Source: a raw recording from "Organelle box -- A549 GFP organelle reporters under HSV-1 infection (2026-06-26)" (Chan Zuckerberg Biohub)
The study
Live A549 human lung adenocarcinoma cells, each well carrying one GFP-tagged organelle marker, are left uninfected or infected with mCherry-tagged herpes simplex virus 1 (HSV-1) at MOI 3 and imaged on a spinning-disk confocal.

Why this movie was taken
It is one of 32 infected fields (wells B1, C1) with this marker, alongside 9 uninfected fields (well A1), collected to follow organelle reporters with and without virus; it was not chosen for what it shows. Four panels of one field: top left, GFP-NPM1 (nucleolus marker), maximum projection that may not span the full cell depth; top right, label-free phase, one plane; bottom left, the virus's mCherry, which fills infected cells, one plane; bottom right, Hoechst (DNA), one plane. Seven frames, at 0, 3, 6, 9, 12, 15 and 18 h after virus was added; 0.352 µm per pixel. Fluorescence is reduced in size and shown at fixed contrast with gamma 0.7; the brightest parts can saturate. No bleaching, drift or focus correction. Cells can move, divide or detach unseen between frames.

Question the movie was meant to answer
Do NPM1 distribution, nuclei, cell shape and viral mCherry signal change over 18 h after virus addition, and if so, when and in which cells?

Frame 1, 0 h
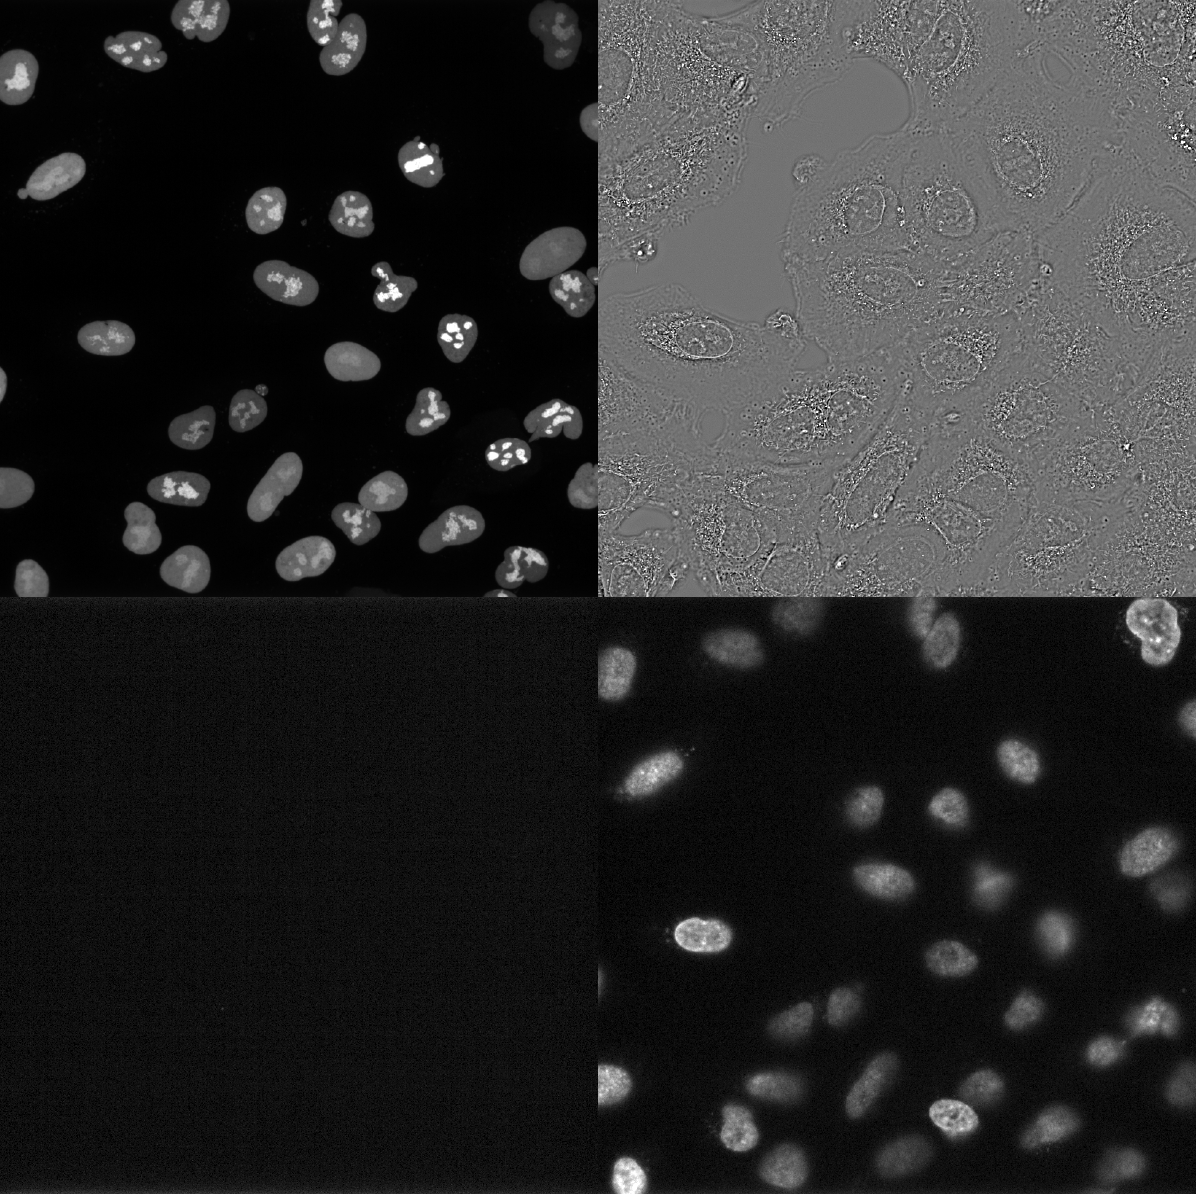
These A549 lung carcinoma cells carry GFP-NPM1, a tagged form of the protein that helps scaffold the granular outer layer of the nucleolus, where ribosomal subunits are assembled. NPM1 is held there by multivalent binding to rRNA and nucleolar proteins and exchanges with the nucleoplasm, so its distribution reports on nucleolar organisation. HSV-1 delivers its genome to the nucleus and builds replication compartments there; in other work these displace host chromatin and disrupt nucleoli. The experiment asks when, and in which cells, that takeover appears.

At 0 h the infection has no visible output: viral mCherry is at background, as expected before viral gene expression. The cells are flat and spread, with granular cytoplasm around oval nuclei and a cell-free gap in the sheet, and Hoechst fills most nuclei without large voids.

The nucleoli already vary. Many nuclei concentrate NPM1 in several compact or lobed bodies, but others hold it almost evenly through the nucleoplasm. This is too early for a viral effect, so it probably reflects differing expression levels or prior nucleolar stress. One nucleus has a bar of NPM1, yet its DNA is a rounded interphase nucleus, not a metaphase plate. A few nuclei carry blebs, and two appear joined by a thin strand, suggesting earlier faulty divisions. Later NPM1 dispersal must therefore be judged cell by cell.

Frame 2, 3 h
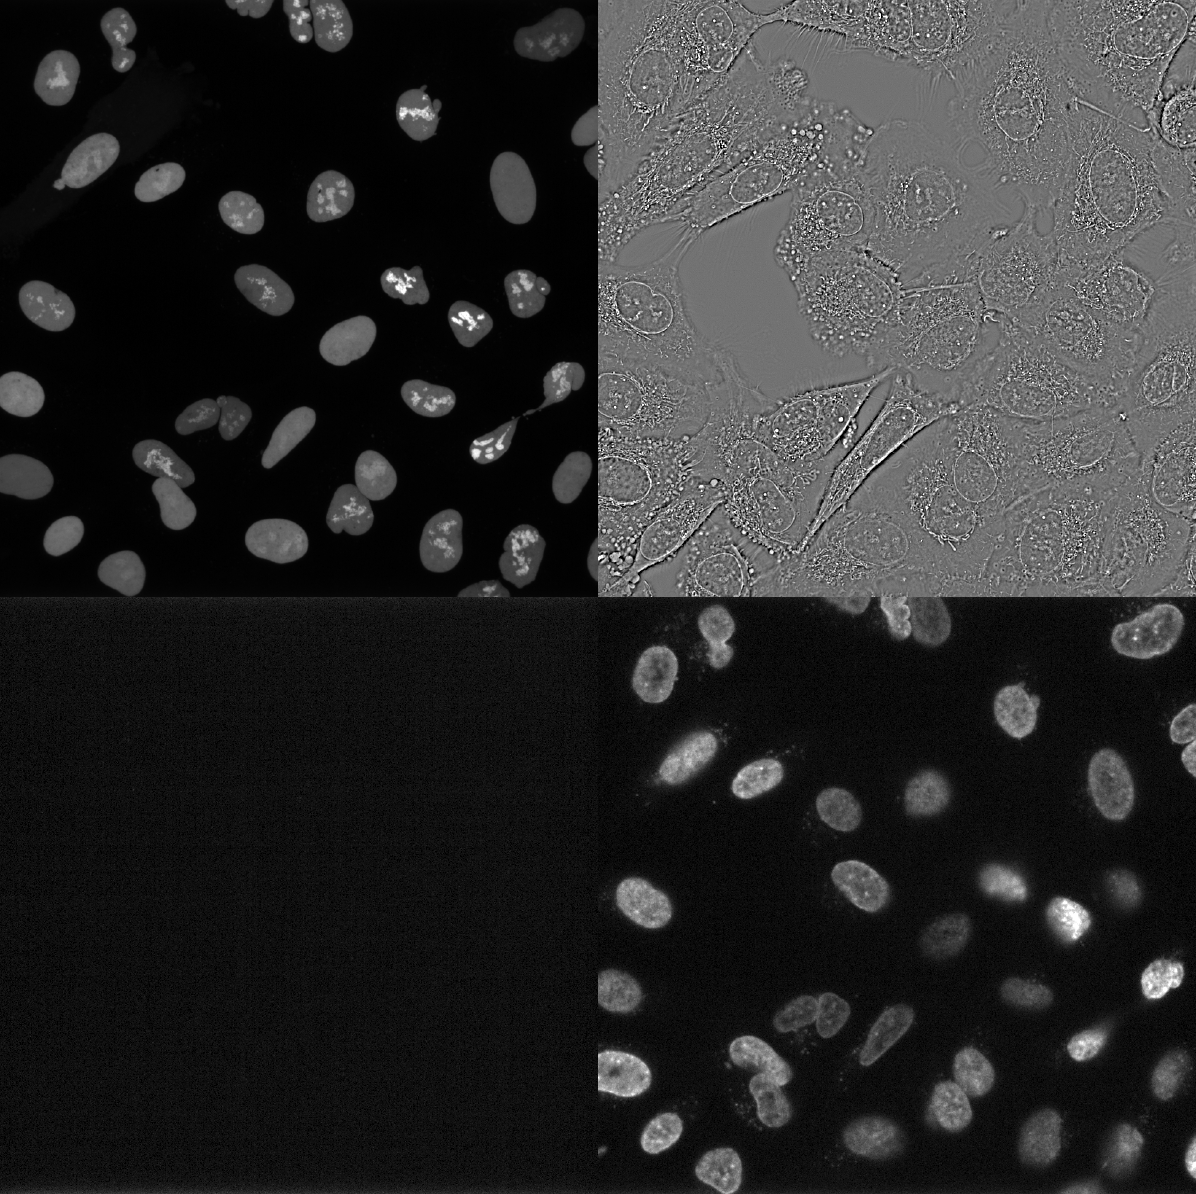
Nucleoli are loosening before infected cells produce detectable viral mCherry. In many followed nuclei, NPM1 goes from compact masses to thinner, fragmented bodies with less contrast against the nucleoplasm: the bar has become ragged, and several nuclei with faint nucleoli are now nearly uniform. Across the field, the typical contrast between nucleolus and nucleoplasm drops by about a third. Other nuclei, including some of the brightest, still hold distinct bodies.

The loosening goes with infection. Two other infected fields, one from a second well, lose contrast in the same interval, whereas two uninfected fields given the same Hoechst and imaging do not. NPM1 is probably losing binding sites as early viral proteins alter rRNA synthesis or nucleolar organisation, with reporter mCherry lagging behind; in other work the HSV-1 protein UL24 alone can redistribute NPM1 (PMC3019417). Which viral step acts here is not reported. Hoechst still fills the nuclei without large voids, so there is no sign of replication compartments.

Some cells beside the gap have narrowed into spindles, and others have vesicle-rich margins, suggesting weaker adhesion or migration. The paired nuclei are now drawn into teardrops along a longer, beaded strand, supporting a persistent chromatin bridge stretched as the cells move apart.

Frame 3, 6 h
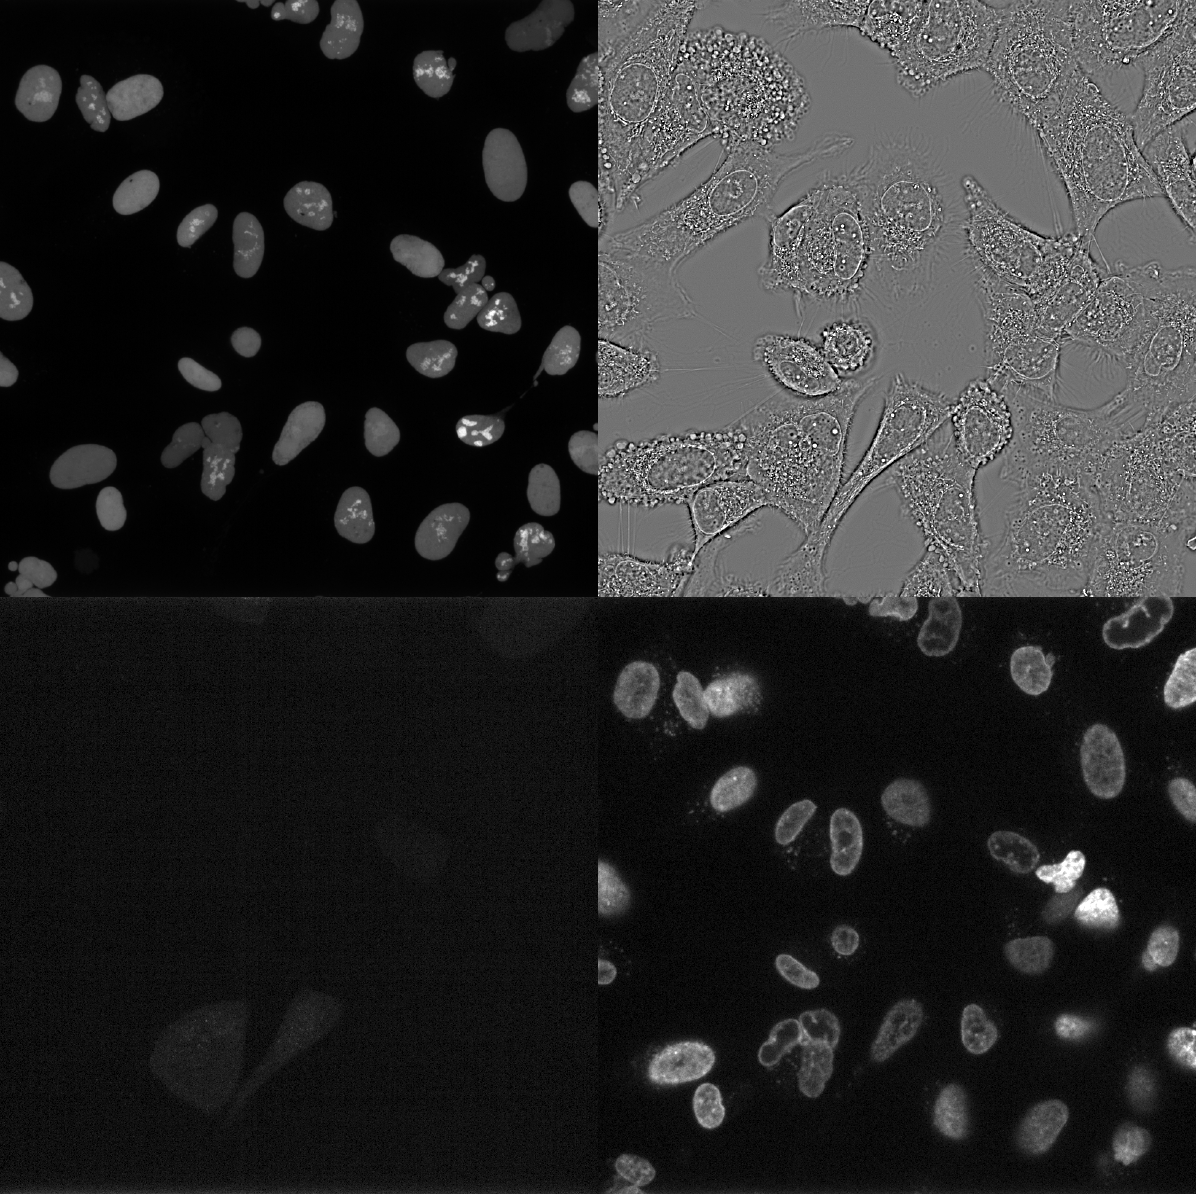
HSV-1 is now visibly remodelling some nuclei. Viral mCherry first appears, faintly, in a few cells, including a broad cell, the spindle beside it and another near the widened gap. Their chromatin has changed too: in the broad cell, two adjoining nuclei that were filled with DNA at 3 h now have a Hoechst rim around dark interiors. A weakly mCherry-positive cell at the field edge shows the same hollowing. Growing viral replication compartments are probably pushing host chromatin to the envelope, although no viral replication protein is labelled here.

In those adjoining nuclei NPM1 bodies have dissolved into a dim, nearly even pool, linking nucleolar breakdown to infection. Yet the same mCherry-filled outline covers a third nucleus that keeps its bodies and filled chromatin. It lay in a neighbouring cell at 3 h, so that cell has probably fused with or slid over the broad one, sharing its mCherry before its own nucleus was remodelled. The spindle's NPM1 was already diffuse at 3 h, so it adds little. Many mCherry-negative nuclei keep distinct bodies.

Cells are also retracting and rounding, including mCherry-negative ones, and the cell-free area more than doubles, from about 7% to 16%. Uninfected fields close their gaps over the same hours, so the retraction is probably driven by infection still below detection.

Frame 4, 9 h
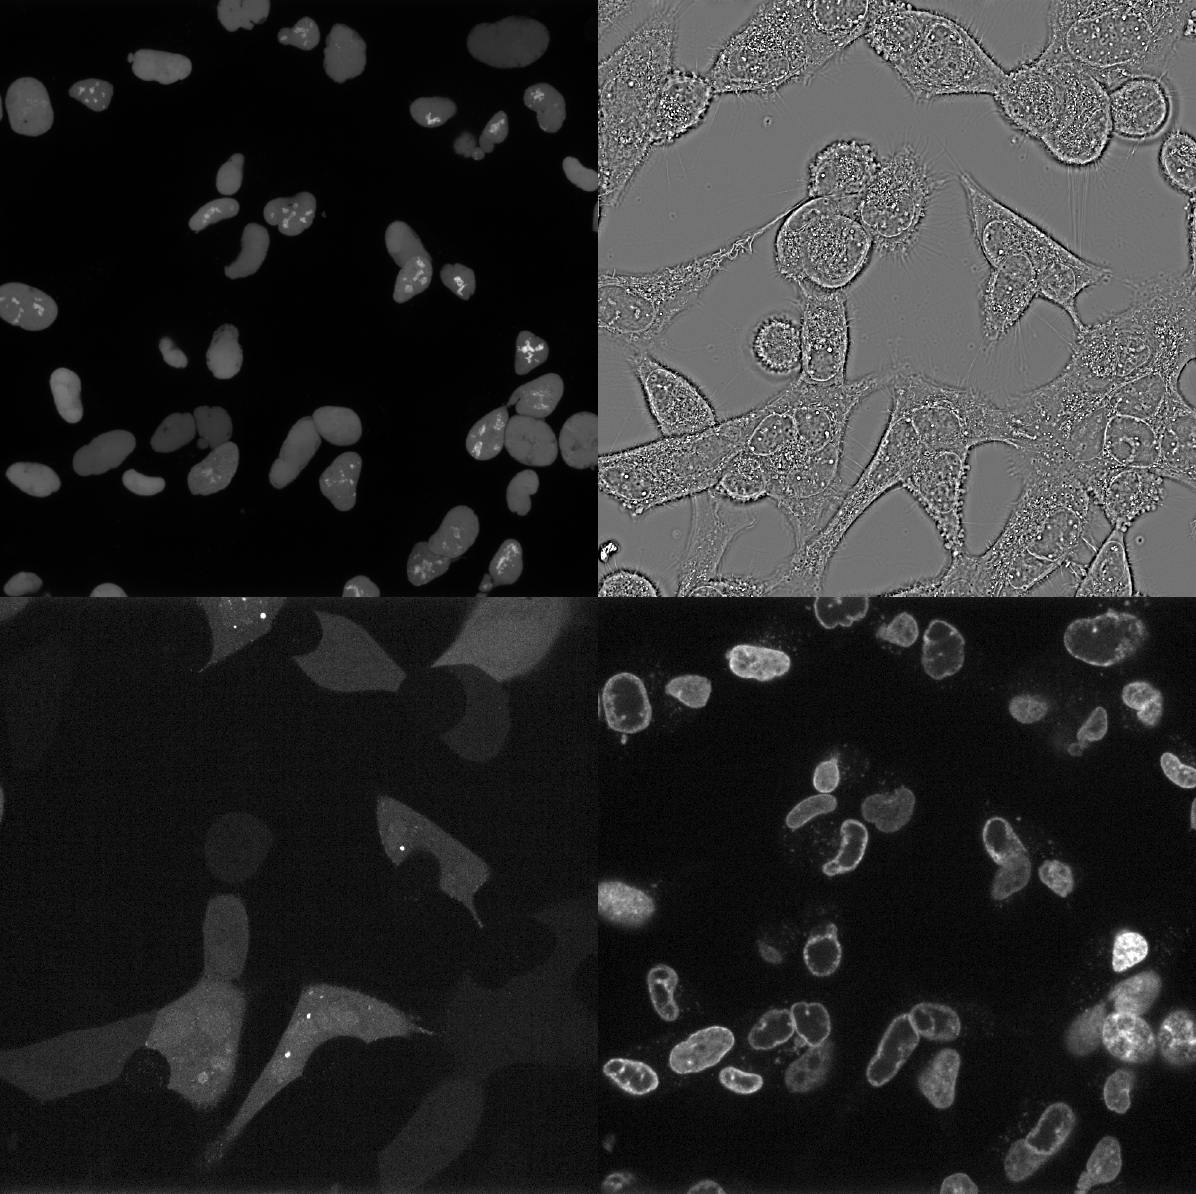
Infection has moved from a few cells to many, at different stages: viral mCherry now fills roughly a dozen cells at widely varying levels, and those positive at 6 h are brighter. Nuclear takeover accompanies it. The broad cell's two adjoining nuclei remain hollow and the third beside them is hollowing as its NPM1 bodies shrink, while the spindle's nucleus and several others now show a Hoechst rim around a dark interior, consistent with expanding replication compartments.

The triangular mCherry-positive cell shows both the link to NPM1 and its limit. Its upper nucleus is hollow with even NPM1; the touching nucleus, lying in an mCherry-free notch, keeps nucleolar bodies and filled chromatin. But a third nucleus, within the mCherry-filled part, also keeps bodies and filled chromatin. NPM1 dispersal therefore follows the state of each nucleus more closely than mCherry in the surrounding cytoplasm, which may arrive by fusion or overlap. A rounding cell beside the gap, only weakly positive, has lost the bodies it held at 6 h and hollowed, so disruption does not require strong mCherry.

The spindle's mCherry area now covers a second hollow nucleus, perhaps through cell fusion or overlap. Bright mCherry puncta, possibly aggregates or vesicles, appear in some cells.

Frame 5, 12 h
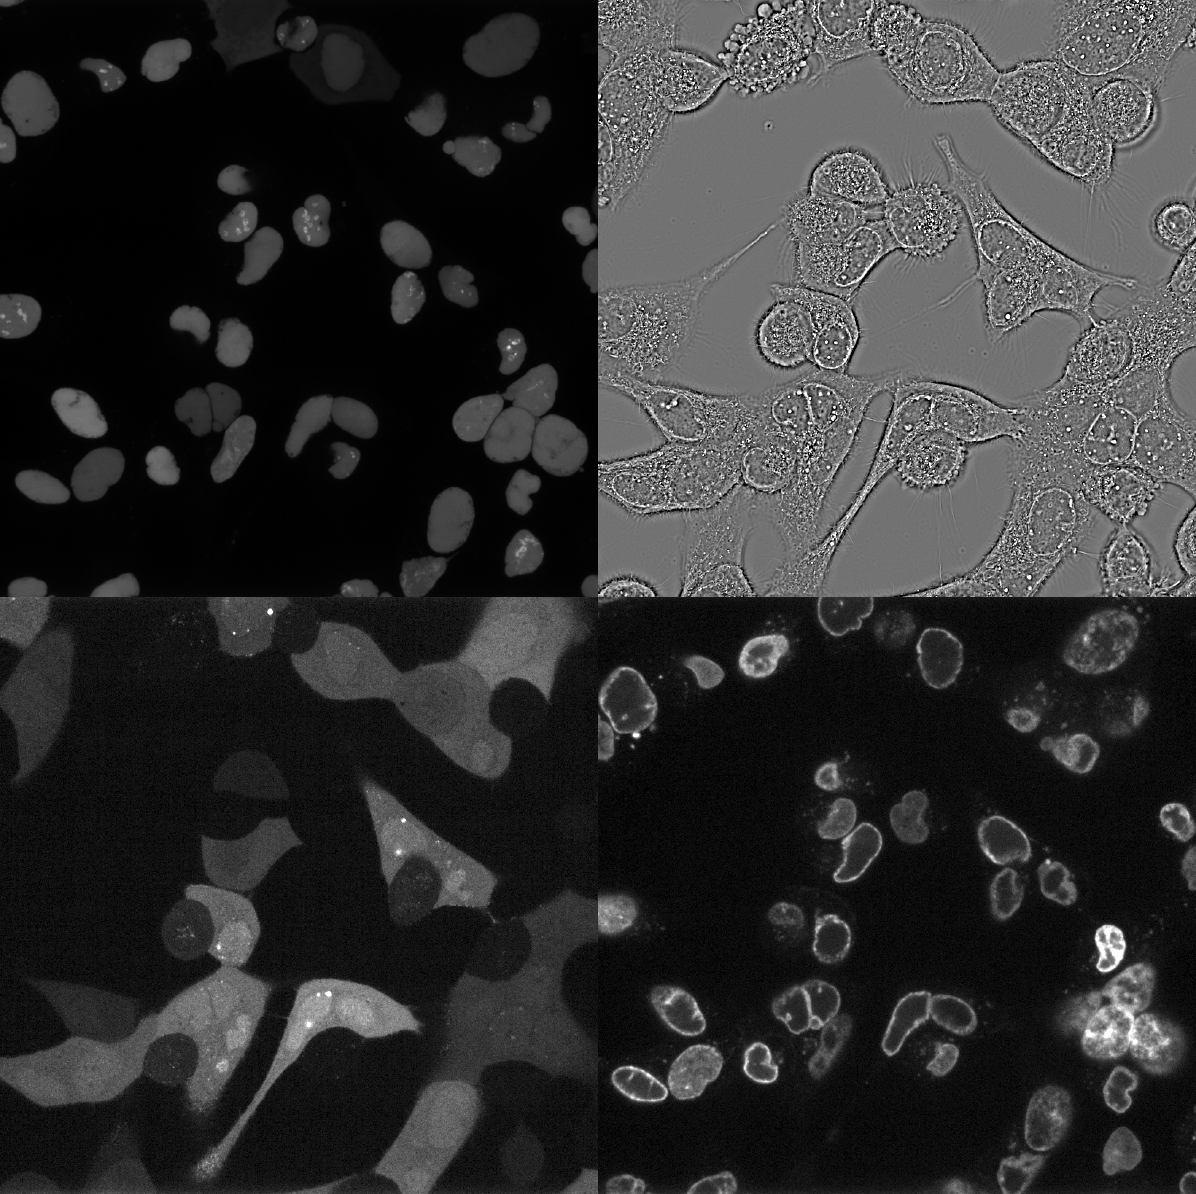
Infection has intensified and, in two cells, NPM1 is now escaping the nucleus. Viral mCherry is brighter in almost every cell positive at 9 h and now appears in several others. In the two adjacent infected cells at the upper edge, GFP-NPM1 fills the cytoplasm too: one keeps a brighter nucleus, though at about half its 9 h level, while the other is nearly even throughout. Both nuclei are hollow with Hoechst rims. The nuclear envelope has probably become leaky, though altered transport is possible; in other work HSV-1 locally disrupts the lamina for capsid egress (PMC8146395) and can impair nuclear pores (PMC6584977). Most infected nuclei still retain diffuse NPM1, so this is a later, separate step from nucleolar dispersal.

In the crowded cluster, two nuclei have lost most of their bodies as the faint mCherry around them strengthened. The triangular cell's touching neighbour has turned weakly mCherry-positive; it keeps a few bodies while its chromatin becomes rimmed, fitting a delayed infection. The third nucleus inside the triangular cell has now hollowed and lost most of its bodies. The round cell of the small central pair is also weakly positive.

Another cell, with no mCherry above background, is blebbing, with diffuse NPM1 and a dark void in its chromatin, perhaps from infection below detection or from stress.

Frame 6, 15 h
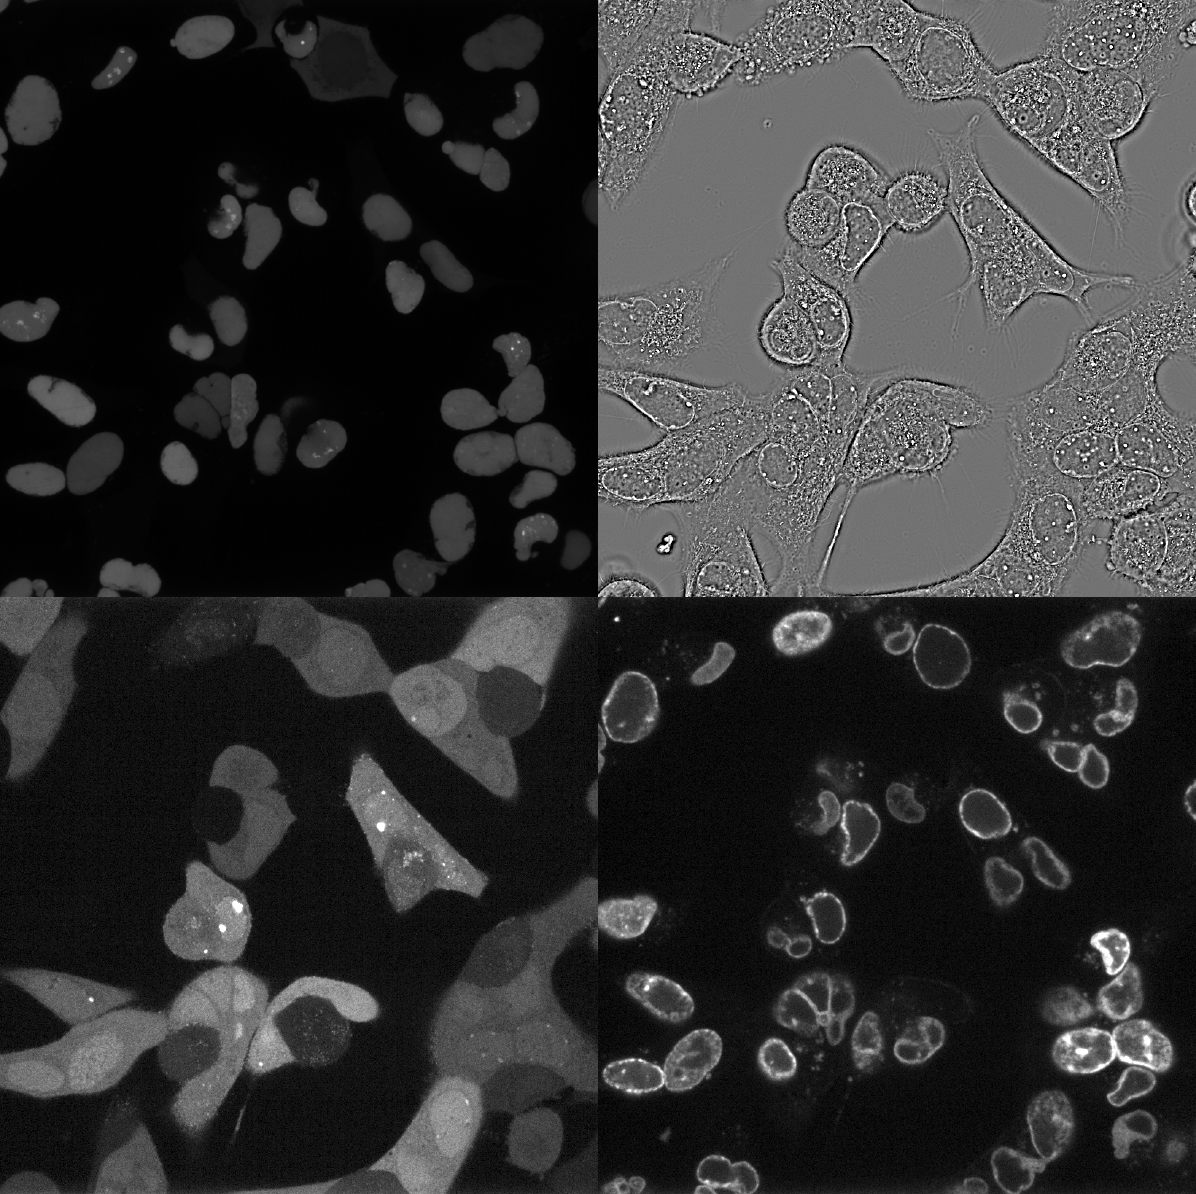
NPM1 escape has gone further, and infection is intensifying in cells that lagged. In the upper-edge cell whose nucleus was still NPM1-bright at 12 h, the nucleus is now dimmer than the cytoplasm, while its Hoechst rim has expanded by about 40% in area. Swelling and leakage would dilute nuclear NPM1, but simple equalisation would not readily take it below the cytoplasm, so replication compartments may be excluding it, or cytoplasmic binding may retain it. A trace of NPM1 now also shows in the cytoplasm of the triangular cell and the cell of the small central pair, whose nuclei remain far brighter. The evenly filled upper-edge neighbour has largely left view, either by detaching or moving.

Of the spindle's paired hollow nuclei, one persists as a smaller body with a lumpy Hoechst rim and dimmer NPM1; the other has faded to a faint smear, suggesting collapse, leakage or movement out of the imaged depth.

The triangular cell's neighbour has brightened about fourfold in mCherry and its nucleolar bodies have nearly gone, supporting delayed infection. The round cell in the small central pair has brightened until its mCherry boundary is almost lost, which could reflect fusion or overlap. Several mCherry-dark cells still keep NPM1 bodies.

The cell blebbing at 12 h has respread and is now mCherry-positive with largely filled chromatin, so it was probably in early infection rather than dying.

